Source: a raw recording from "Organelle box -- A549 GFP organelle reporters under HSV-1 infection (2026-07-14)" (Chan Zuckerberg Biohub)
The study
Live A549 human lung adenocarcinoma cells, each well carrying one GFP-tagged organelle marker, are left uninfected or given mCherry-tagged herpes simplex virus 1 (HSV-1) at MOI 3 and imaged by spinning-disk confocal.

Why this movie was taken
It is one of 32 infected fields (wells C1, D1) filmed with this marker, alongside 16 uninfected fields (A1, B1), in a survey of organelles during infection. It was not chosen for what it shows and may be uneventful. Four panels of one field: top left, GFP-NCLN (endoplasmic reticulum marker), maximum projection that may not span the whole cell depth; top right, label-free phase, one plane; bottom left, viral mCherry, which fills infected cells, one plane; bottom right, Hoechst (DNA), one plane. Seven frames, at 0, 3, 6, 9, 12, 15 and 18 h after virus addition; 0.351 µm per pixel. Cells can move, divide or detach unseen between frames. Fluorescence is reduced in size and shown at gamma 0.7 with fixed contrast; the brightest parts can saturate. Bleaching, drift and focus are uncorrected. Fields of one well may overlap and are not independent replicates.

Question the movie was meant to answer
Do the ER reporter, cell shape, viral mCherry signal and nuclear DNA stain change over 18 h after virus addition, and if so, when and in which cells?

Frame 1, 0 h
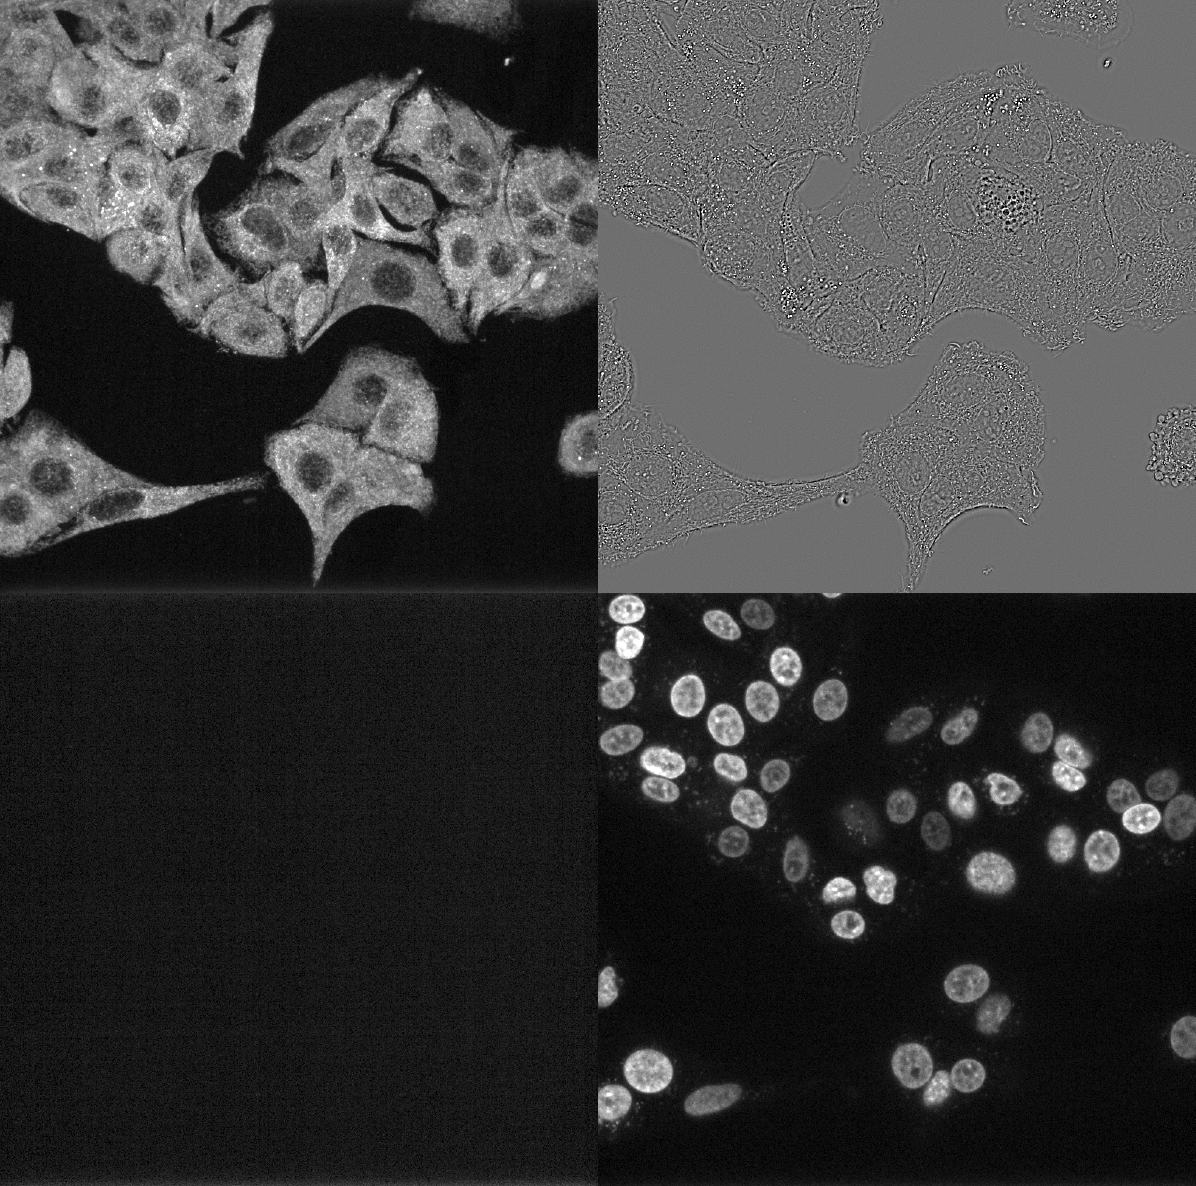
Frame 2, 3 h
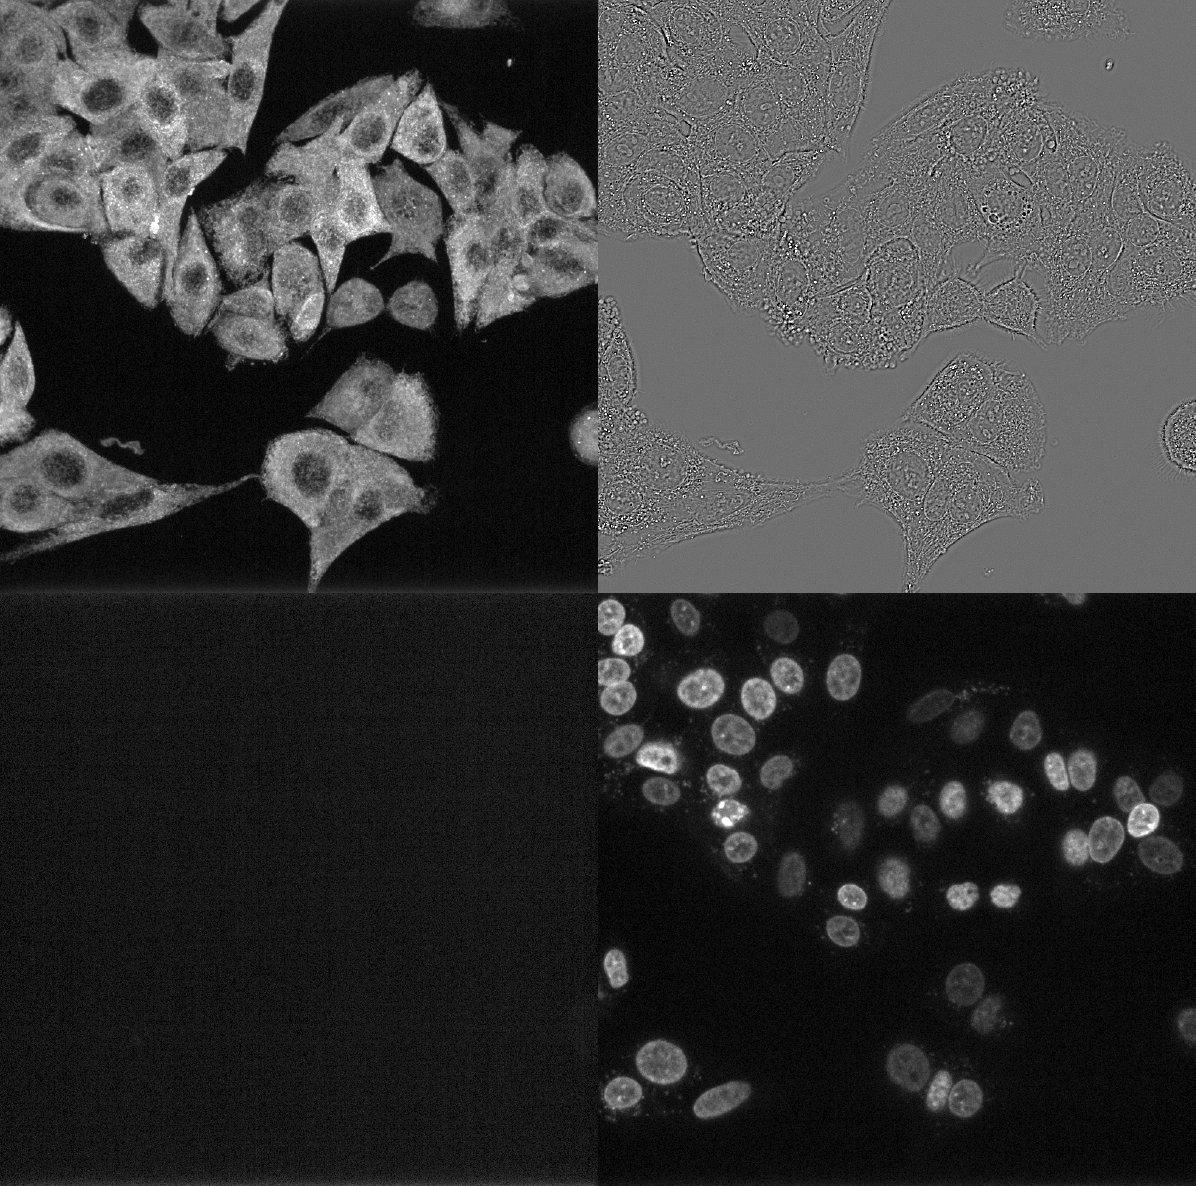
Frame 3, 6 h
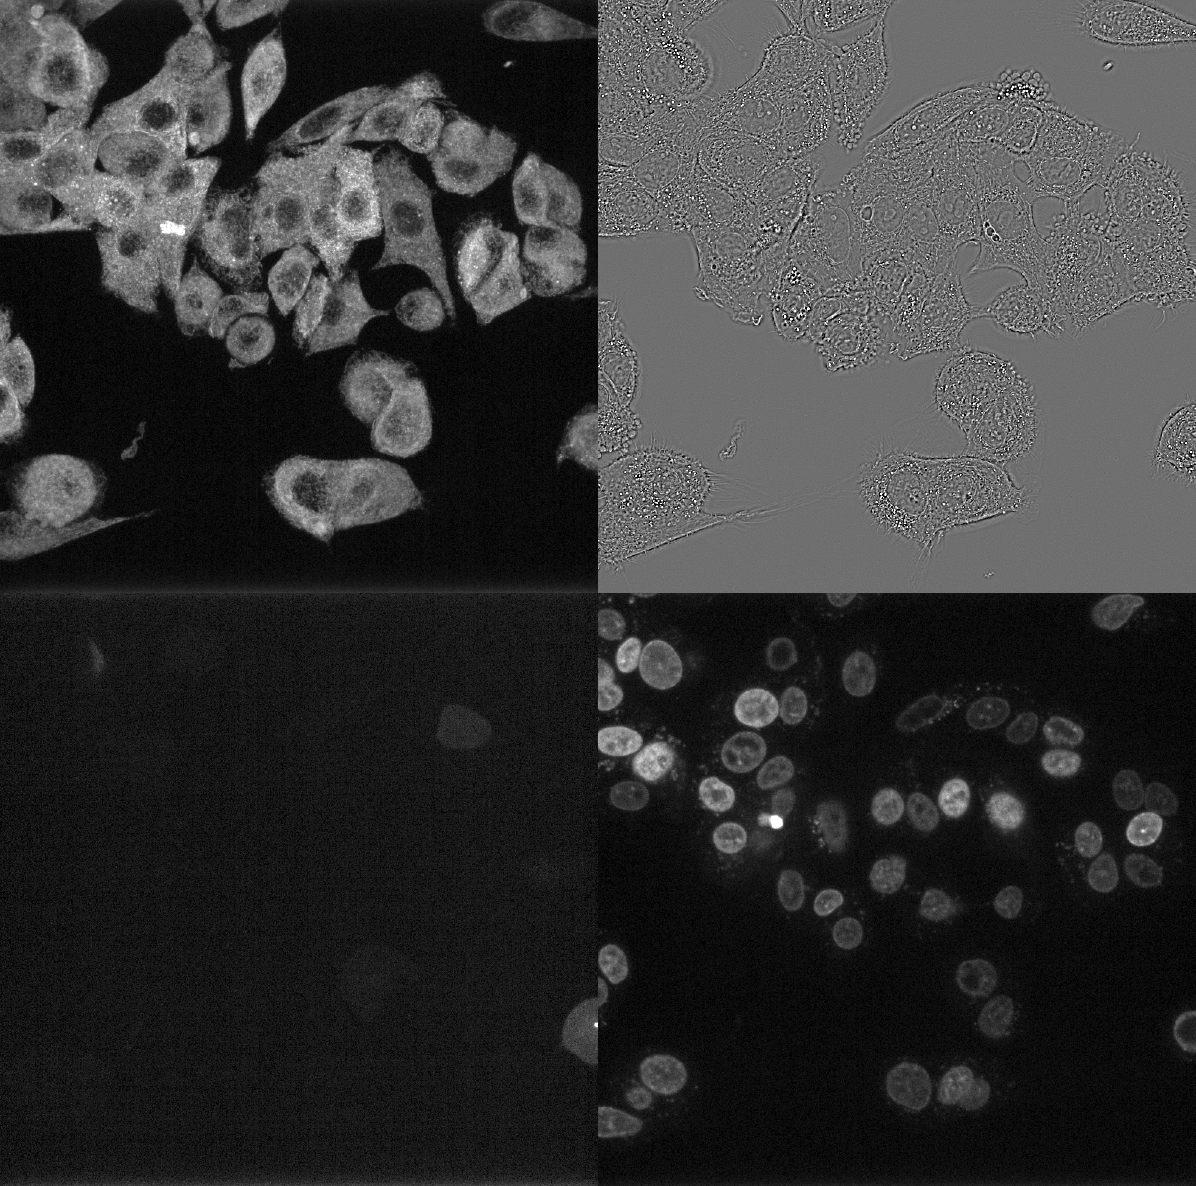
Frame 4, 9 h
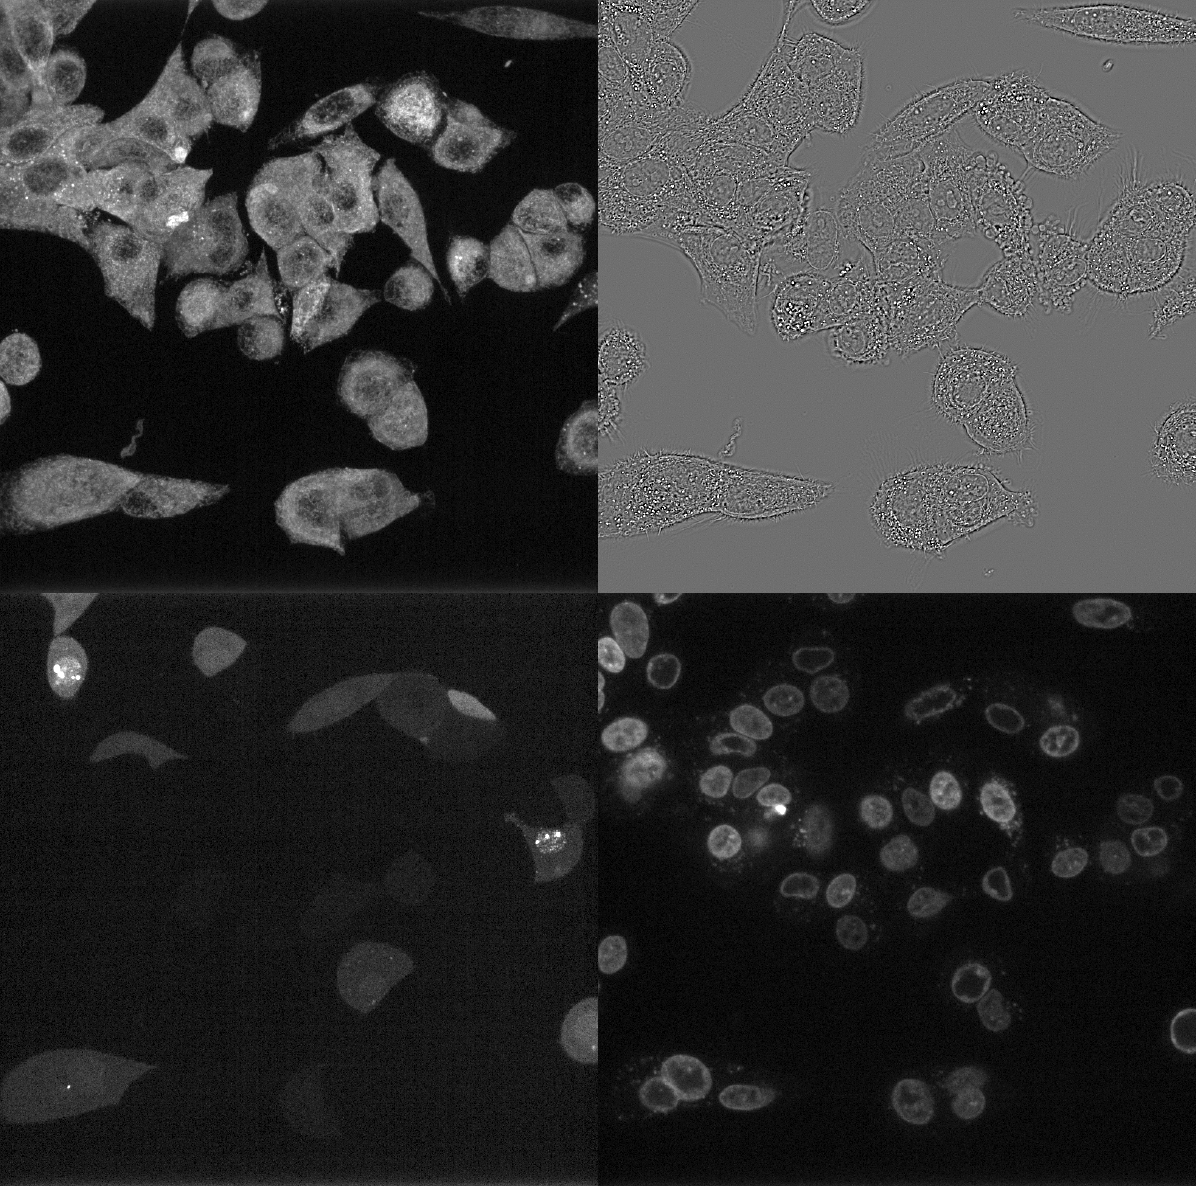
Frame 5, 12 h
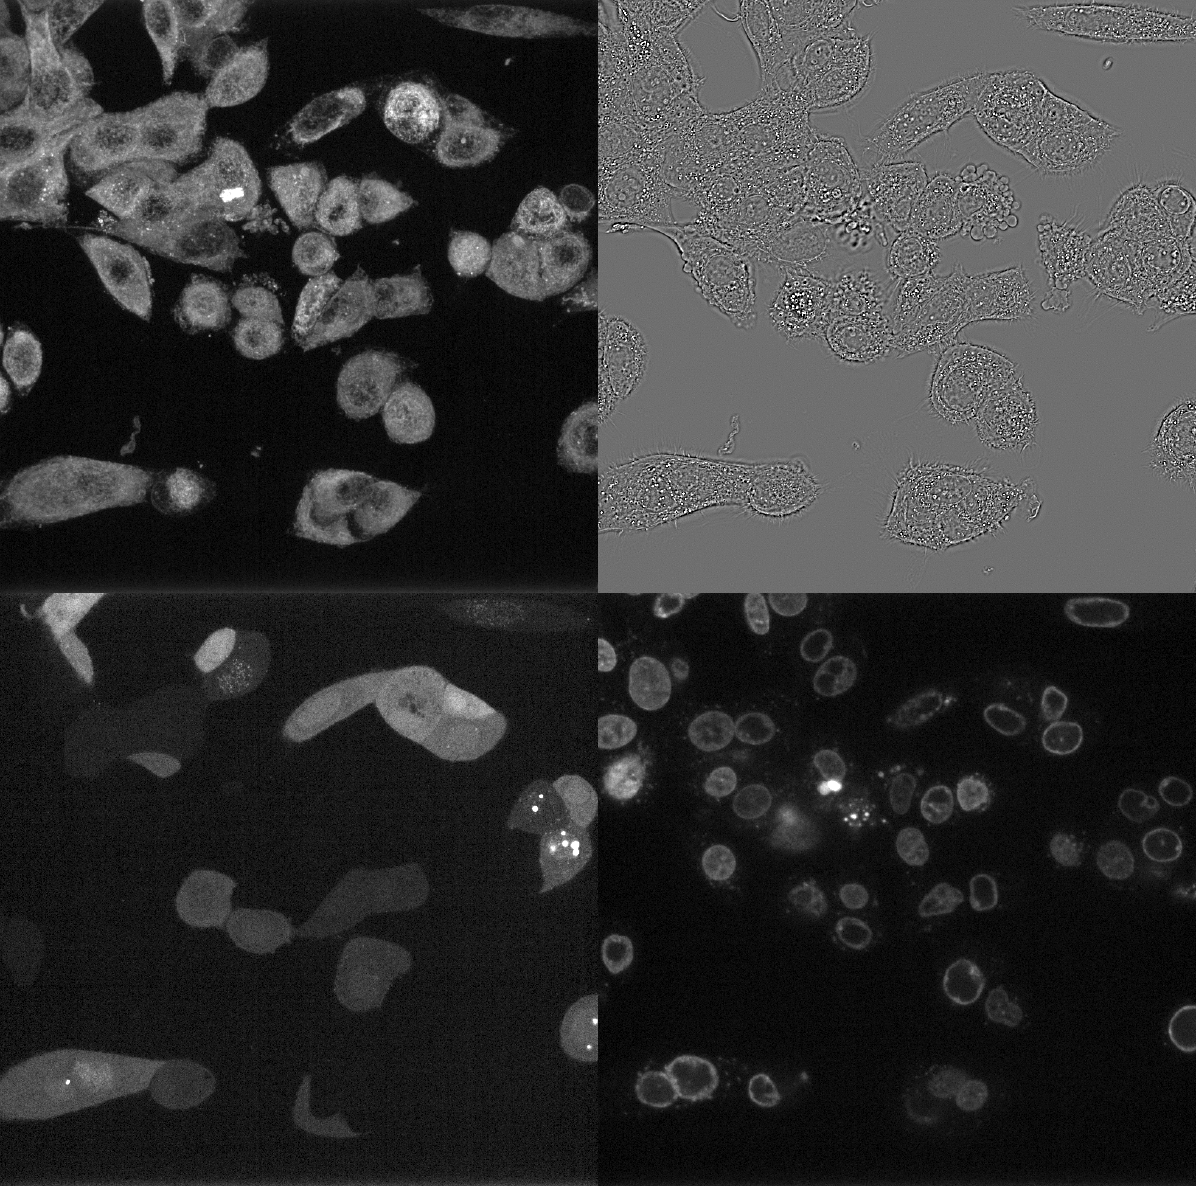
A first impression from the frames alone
A broad contraction wave between 3 and 6 h precedes visible viral expression. Seen: cells that were spread with tapered processes at 3 h are pulled in by 6 h, most still mCherry-dark, and cell cover falls while uninfected fields grow fuller. Inference: the shared timing, despite widely staggered mCherry onset, suggests a trigger common to cells, such as incoming virion proteins, receptor signalling, inoculum contents or a secreted signal, instead of late viral expression. Medium handling confined to infected wells cannot be excluded.

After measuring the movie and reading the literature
Cells retract before the viral reporter lights up
In four of four filmed fields given herpes simplex virus, and in neither of two uninfected fields, lung cells pulled in their edges, mostly between 3 and 9 hours, while most nuclei still showed no red viral marker; this is probably ordinary early virus damage ahead of a reporter that becomes visible later, but the cause was not tested.

The tests that would name the cause (inactivated virus, virus-free inoculum, an immediate-early marker, dense imaging) cannot be run on these movies, so cause is inferred throughout.

Seen: cells retract in 4 of 4 infected fields and in 0 of 2 uninfected fields, which fill in. These come from only two wells per condition. In the main field ER cover goes 0.555, 0.534, 0.469, 0.421 at 0, 3, 6, 9 h with nuclear counts about level. A threshold relative to in-cell brightness agrees. The pair, clump and lower-left group are visibly pulled in by 6 h.

It is not a wave confined to 3-6 h. ER cover has its largest step at 3-6 h in 3 of 4 fields, but phase cover, which keeps thin lamellae, has it at 6-9 h in 3 of 4, and before 3 h phase falls only in the two D1 fields. The GFP maximum projection may miss cell depth and dim lamellae, and Hoechst and mCherry are single planes. These can enlarge the early ER loss and hide some mCherry, but not create a phase decline that controls lack. Two border cells that look contracted at 3 h are probably new daughters.

Most nuclei are indeed mCherry-dark at 6 h, 131 of 174, yet about 144 of 168 are positive in the last frame. Of six named retracted cells, one was clearly positive at 6 h, three at 9 h and a fourth by eye at 12 h; two stay near background to 18 h in that plane.

Dark nuclei at 6 h are dimmer in Hoechst than controls, medians 0.135-0.160 against 0.234-0.257, and positive nuclei dimmer again. This fits infection before visible mCherry. Against it, distributions overlap, chromatin rings are not clearly raised, and rounding can itself dim a single-plane nucleus.

So the inference of a shared trigger separate from viral expression is not supported, though not excluded. At MOI 3 most cells should receive virus together (inference), and published mCherry onset varies by over 3 h. The nearest opened paper reports stress-fibre change before its red marker, with rounding as it appears, in fibroblasts. Against a purely early cause, rounding has been tied to late proteins, and HeLa cells show effects only from 8-10 h.

No mock-inoculum well is described. I judge this most likely (about 70%) to be known early cytopathic retraction ahead of reporter visibility; what is left as new is only the cover curves in A549.

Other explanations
1. Population-wide trigger from virion proteins, receptor signalling or a secreted factor, independent of viral gene expression (about 12%). For: 131 of 174 nuclei are dark at 6 h; 2 of 6 named retracted cells stay near background. Against: gradual decline whose largest step differs between fields and measures; dim dark nuclei (confounded as stated). At MOI 3 about 95% of cells expect an infectious unit (Poisson, inference), so similar timing also follows from direct infection.
2. Inoculum composition or handling confined to infected wells (about 8%). For: no mock-inoculum well is described. Against: slow decline over hours. Recovery is at most slight after 9 h (D1_3 phase 0.712 to 0.718, D1_4 0.568 to 0.581 from 12 to 15 h). Not excluded.
3. Mechanical pull or lost junctions from infected neighbours (about 7%, may coexist). For: retracted dark cells touch positive ones in the pair and clump. Not testable at 3 h spacing.
4. Measurement artefact alone (about 3%): bleaching, thresholds or ER leaving lamellae enlarge the GFP loss, but phase also falls and controls rise.
5. Mitosis explains only the two compact cells at the lower central border at 3 h.

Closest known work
PMC7948757 (opened, passages) is nearest. eYFP-ICP0 / gC-mCherry HSV-1, MOI 3, HFF cells: asynchronous stages; actin stress-fibre changes seem to start in stage 2, before gC-mCherry appears in stage 3, and cells usually start to round in stage 3. Same: cytoskeletal change begins before a red reporter. Differs: human fibroblasts, a late gC fusion, and rounding itself falls with mCherry, not clearly before it. Left as new: only field-level cover curves in A549 with this reporter.
PMC5671993 (opened, passages): mCherry onset differs by more than 3 h between Vero cells at MOI 5; no cell-area measure in the passages read.
PMC6249643 (opened, passages): HSV-1-GFP in HeLa, MOI 10, cytopathic effect from 8-10 h, later than here.
PMC10317221 (opened, passages): rounding linked to late proteins in human fibroblasts; against an early-gene cause.
PMC5215335 (opened, passages): pUL7-pUL51 stabilises focal adhesions; deletion mutants round faster.
PMC6832731 (opened, passages): replication compartments enlarge after about 4 h in Vero cells and chromatin moves outward.
PMC13011426 (opened, passages): for an ICP27-deletion virus, ICP4 protein at 2 h with timing similar to wild type; ICP8 at 4 h in all cell types but HFF.
PMC10385634 (abstract opening only): ICP4-linked Rap1b activation early in infection.

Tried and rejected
Corrected on re-checking: an earlier draft said five of seven named dark cells brightened by 9 h and counted the two border daughters; these had divided and re-spread, so they are dropped. An earlier claim that cover shows no recovery was too strong.
Bleaching as sole cause: rejected with relative threshold and phase. Cell detachment as main cause: nuclei flat in the main field, but falling in D1_4. Coarse phase (5 px) smooths over gaps and gave weaker, later drops (D1_3 0.819 to 0.814 from 3 to 6 h; C1_5 slightly up); a 2 px version was used. Raw mCherry fraction gave 7-13% positive at 0 h from uneven background, so a flat field from control frames was subtracted; one false positive nucleus remained at 0 h in each of C1_5 and A1_1. Ring metric noisy at 0 h (0.78-1.06), not used for dark cells. Per-cell tracking across all cells not attempted. Searches for virion-triggered or UV-virus rounding gave no direct match.

